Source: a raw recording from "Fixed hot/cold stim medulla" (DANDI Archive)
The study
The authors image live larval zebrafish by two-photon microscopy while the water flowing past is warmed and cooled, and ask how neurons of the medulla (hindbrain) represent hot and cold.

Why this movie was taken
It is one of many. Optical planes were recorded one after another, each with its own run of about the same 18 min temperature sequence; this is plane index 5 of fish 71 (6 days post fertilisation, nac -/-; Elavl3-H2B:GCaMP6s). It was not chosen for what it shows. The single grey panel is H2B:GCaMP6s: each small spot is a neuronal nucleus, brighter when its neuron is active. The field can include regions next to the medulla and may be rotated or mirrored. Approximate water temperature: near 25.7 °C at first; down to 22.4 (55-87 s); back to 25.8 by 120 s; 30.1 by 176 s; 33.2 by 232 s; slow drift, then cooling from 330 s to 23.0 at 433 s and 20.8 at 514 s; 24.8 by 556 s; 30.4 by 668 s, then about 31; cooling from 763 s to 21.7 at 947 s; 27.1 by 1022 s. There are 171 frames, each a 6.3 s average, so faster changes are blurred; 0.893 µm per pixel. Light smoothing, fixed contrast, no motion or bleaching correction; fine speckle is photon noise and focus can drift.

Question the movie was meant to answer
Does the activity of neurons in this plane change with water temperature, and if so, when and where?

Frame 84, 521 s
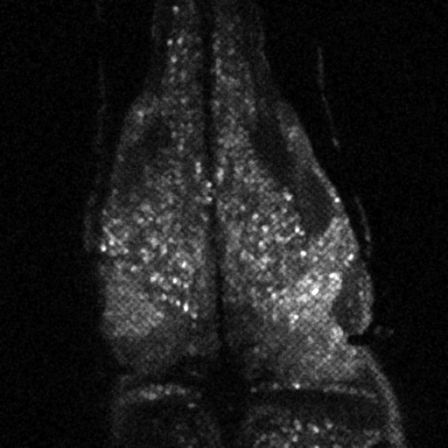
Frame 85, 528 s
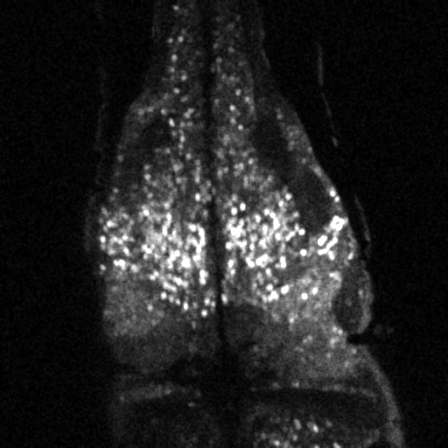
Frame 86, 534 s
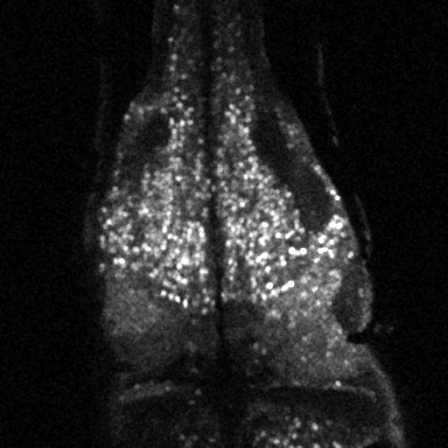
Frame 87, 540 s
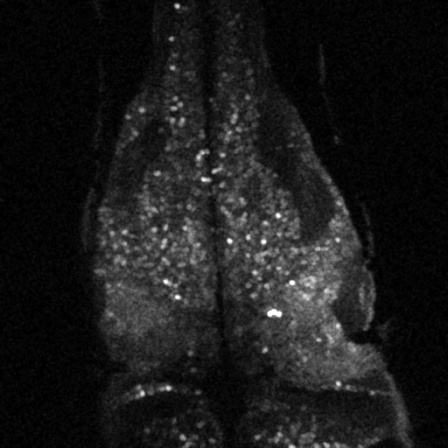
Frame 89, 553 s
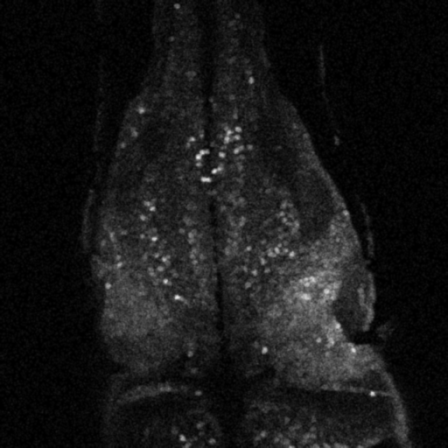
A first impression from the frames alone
A near-population-wide medullary burst at rewarming stops at a sharp rostral border and peaks rostrally before caudally. Seen: from 521 to 528 s dozens of nuclei become intense on both sides. At 534 s the rostral rows ease while the middle and caudal medulla fill in, and by 540-553 s the burst is gone although the water is still warming. The most rostral active nuclei form a transverse row, and beyond it the probable cerebellar fields and tectum do not rise. It is the strongest event in the movie, far above the temperature-linked responses. Established: nuclear GCaMP6s integrates and decays over seconds, so a brief episode would look like this. Inference: a shared swim, struggle or arousal drive triggered by the cold-to-warm turn. A slow rostrocaudal spread is an alternative, but two 6 s averages cannot establish propagation. A spreading depolarisation is less likely because the signal collapses so quickly.

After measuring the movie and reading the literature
Brief medulla burst, possibly a struggle, cause untested
In one young zebrafish about 40 to 70 per cent of the nuclei that could be picked out in the medulla brightened together for 12 to 20 seconds; a near-identical burst came back once in a neighbouring plane, also during rewarming, and weaker ones came during cooling, so it may be a struggle or arousal event, but no tail recording exists to test that.

What cannot be tested comes first: there is no tail, pump or raw-rate trace, and every strong burst is from fish 71. The cause is therefore inferred.

The burst itself is real. The medulla rises on both sides at 521 s, peaks at 528-534 s and is back to baseline by about 547 s. A depth index from neighbouring planes stays flat until frame 86, so focus did not create it; a focus step at frame 87 may sharpen its collapse, though plane 6 collapses as fast. 'Near-population-wide' is too strong. Among nuclei picked without event frames, 161 of 408 in the medulla more than double (quiet windows: 5.5% median, 17.6% at most), against 6 of 101 in the probable cerebellum and 10 of 70 in the tectum. Picking on the burst frames gives 250 of 343, a figure biased upwards. The rostral border is about 20-33 µm wide here.

A near-identical burst occurs in plane 6 of the same fish (187 of 409 nuclei; 1 of 5 other movies), with weaker cooling events in both planes and a deep one in plane 11 at near-steady temperature. The evidence on rewarming is mixed. Seven of nine rewarmings in planes 3, 5 and 6 have no burst, and two of nine coolings have a weaker one. Yet both strong bursts fall in rewarming, 10% of the time (chance about 0.01, post hoc), with different delays from the turn, and both cooling events come at 918-930 s. Rewarming is neither needed nor sufficient, but temperature change may favour the burst.

My best reading is a struggle or arousal episode (about 60%), perhaps provoked by temperature change. Streaking and displacement fit it; larger displacement in plane 3 without a burst, and slow thermal shift of the tissue, count against reading motion as proof.

Rostral medulla peaks before caudal in both strong events (rho -0.26 and -0.28), but the order reverses in the cooling events (+0.19 and +0.23), and onset shares are similar. A fixed wave is not supported, and 6.3 s averages cannot resolve one. The border is not fixed either: the plane 6 cooling event recruits 33 of 81 tectal nuclei.

The record does not mention this, and no paper was found. The nearest work opened, PMC12393609, already shows hindbrain-dominated motor activity with scored struggles in the same indicator. What remains new is the map and timing of single bursts during thermal stimulation, in one fish.

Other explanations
1) Temperature change triggers or gates the burst (directly or by provoking a struggle), about 35% as trigger; this overlaps with the motor reading. For: 2 of 2 strong bursts in rewarming, p about 0.01 post hoc; cooling events aligned at 918-930 s in two planes; warm-map resemblance 0.52. Against: 7 of 9 rewarmings and 7 of 9 coolings without one; lags from the cold-to-warm turn differ (about 7 s in main, about 20 s in plane 6); plane 11 burst at near-steady temperature.
2) A purely sensory thermal response without movement, about 15%. Against: brief, absent at most equal temperature changes.
3) Mechanical jolt from flow or valve, about 10%: fits image displacement; no pump trace.
4) Seizure-like discharge, about 5%: PTZ events involve all major regions (PMC6424556), whereas cerebellum here is 6 of 101.
5) Slow propagating wave or spreading depolarisation, about 3%: similar onset share rostrally and caudally, near baseline two frames after peak.
6) Focus artefact, <3% for the rise; the f87 step may sharpen the collapse in main, but plane 6 falls as fast.
Peak order: caudal later in the two strong events (rho -0.26, n 156; -0.28, n 202) but REVERSED in the two cooling events (+0.19, n 114; +0.23, n 175). A fixed rostral-to-caudal wave is not supported; differing durations or successive bouts are possible, untested.

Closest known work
PMC12393609 (opened in passages), nearest: two-photon Elavl3-H2B-GCaMP6s, head-restrained, tail-free larvae with struggles scored; elevated motor-associated activity mainly in hindbrain groups. Same: indicator, method, hindbrain motor activity. Differs: compares catecholamine-deficient fish, no thermal stimulus; passages read show no single-event map or border. Left as new: the map, the rostral limit and the timing of single bursts during thermal stimulation, in one fish.
PMC6134141 (opened in passages): hindbrain swim mapping; struggles and escapes excluded.
PMC4841782 (opened in passages): brain-wide fictive swim maps, hindbrain cells tuned to swim amplitude and direction, weaker cerebellar signals.
PMC6424556 (opened in passages): PTZ seizures involve all major regions, anterior to posterior; 4-AP transients limited to cerebellum and hindbrain.
PMC10445687 (not opened; abstract opening): slow spreading depolarisation after hyperthermic seizure in mice.

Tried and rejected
Depth change as cause: rejected with the plane 3/6 index. 'Near-population-wide': narrowed after picking nuclei without event frames. My first claim that timing is unrelated to rewarming: withdrawn, since 2 of 2 strong bursts fall there. A fixed rostrocaudal wave: onset correlations have opposite signs in the twin events (-0.21, +0.38) and peak order reverses in the cooling events. A fixed rostral limit: fails in the plane 6 cooling event, where 33 of 81 tectal and 18 of 120 cerebellar nuclei are recruited. Landmark motion: inconclusive, mixed with thermal shift. The global 2x-median index confused slow temperature responses with bursts in fish 90, so a local index was used. First script failed on a missing module. Not possible here: raw-rate onset, tail trace, pump trace. Effects of data handling: the 6.3 s averages merge frames (several bouts may look like one, and order within a bin is lost); smoothing widens the border; clipping lowers peaks slightly; none of these would create a 2.8-fold regional rise.

